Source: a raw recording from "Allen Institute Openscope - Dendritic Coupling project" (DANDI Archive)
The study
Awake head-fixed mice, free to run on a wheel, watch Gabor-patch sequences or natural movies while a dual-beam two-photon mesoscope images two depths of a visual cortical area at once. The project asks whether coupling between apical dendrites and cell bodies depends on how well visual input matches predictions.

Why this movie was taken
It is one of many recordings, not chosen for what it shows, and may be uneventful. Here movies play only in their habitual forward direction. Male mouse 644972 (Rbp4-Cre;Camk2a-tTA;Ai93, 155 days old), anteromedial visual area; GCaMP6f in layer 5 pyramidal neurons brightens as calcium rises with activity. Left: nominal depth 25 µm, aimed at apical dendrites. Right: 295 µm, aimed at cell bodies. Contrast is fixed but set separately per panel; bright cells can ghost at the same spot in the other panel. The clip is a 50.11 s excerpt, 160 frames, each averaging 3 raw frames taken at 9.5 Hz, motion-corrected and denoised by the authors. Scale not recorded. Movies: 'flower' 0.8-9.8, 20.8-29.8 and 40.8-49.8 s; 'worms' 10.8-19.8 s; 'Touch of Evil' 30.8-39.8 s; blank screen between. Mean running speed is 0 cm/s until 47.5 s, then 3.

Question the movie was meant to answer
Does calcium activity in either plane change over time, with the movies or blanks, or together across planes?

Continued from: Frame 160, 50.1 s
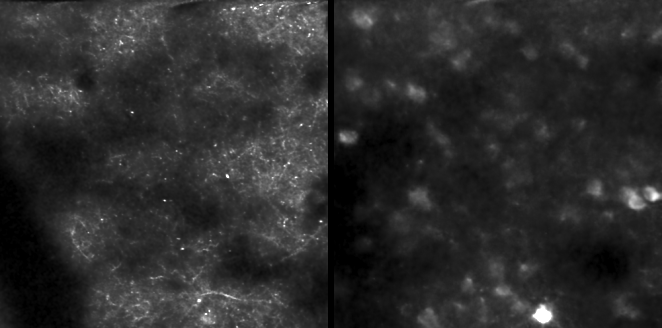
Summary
Layer 5 pyramidal neurons combine input on dendrites near the soma with input on apical tufts in layer 1. In other work, spikes can travel back into the tuft, and tuft calcium spikes can promote bursting. Here GCaMP6f reports sparse, staggered bouts, mostly fading within about a second, while most cells hold a resting glow. Small subsets overlapped: several somata at 18.3–19.2 s, scattered tuft branches with one soma at 20.2–20.5 s, and four somata around 24.6 s without clear tuft activity. One soma and a nearby long apical branch surged together at 27.7, 31.5 and 49.2 s, but the soma fired without the branch at 24.6 and 37.5 s. A smaller soma touching it burst at 33.1 and 34.7 s with four quite different tuft branches. A tuft patch flared with the same thin deep structure at 8.5, 29.3 and 43.2 s. At 44.4–44.8 s another neuron burst strongly, filling its proximal dendrites, as several tuft branches lit up; the tuft signal fell first. The mouse was still until running was recorded from 47.5 s, when about six deep structures were raised at once, the most in the clip.

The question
The movie answers it partly. Calcium clearly changes over time in both planes. No consistent locking to movies or blanks appears: mean signal did not differ clearly between them, and activity across the three 'flower' showings was no more alike than after shuffling its timing. Single cells remain candidates. One soma fired around the first three movie onsets (0.9, 11.0, 20.8 s), twice starting before the onset, but also at 35.6 s and not at the last two onsets. Two others fired about 6 and 7 s into the first and third 'flower' but not at those times in the second. 'Worms' and 'Touch of Evil' played once. The planes do sometimes change together: soma–branch pairs at different lateral positions, where ghosts cannot act, coincided more often than expected by chance. They also change separately, as at 4.4, 16.4 and 24.6 s. Neither shared identity nor the leading compartment is established. The two panels' overall brightness also fluctuates together, partly even in the dark flank, so that alone is not evidence of coupling.

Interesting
First, soma and branch couple conditionally. The long branch joins some somatic bursts but not others, including one at 24.6 s about as bright as the paired burst at 27.7 s, so somatic brightness alone does not predict it. The touching neighbour behaves similarly: weak at 29.9 s without its branches, strong at 33.1 and 34.7 s with them. In V1, about 40% of layer 5 somatic events fade before the distal tuft, and in slices distal signals needed spiking above about 50 Hz (PMC6974354), so spike frequency may be the gate. Confidence is moderate for the pattern, low for the mechanism, because display saturation hides somatic peaks. Tracing the dendrites through a z-stack and recording spikes during fast imaging would test it.

Second, several separated branches switch on with the burst at 44.4–44.8 s and off by 45.1 s, before the soma dims. They could be one wide tuft whose thin branches clear calcium quickly. Confidence is moderate for the order, low for shared identity. Sparse labelling and raw-trace decay fits would test it.

Third, tuft branches flash in one neighbourhood at 4.4 and 16.4 s without a soma brightening beneath them. Since nearly all tuft events reach the soma in other work (PMC6974354), their somata probably lie outside the imaged plane; a local dendritic event is the alternative. Confidence is low. Imaging along the traced apical trunk, with local blockade of dendritic NMDA receptors or calcium channels, would help separate these.

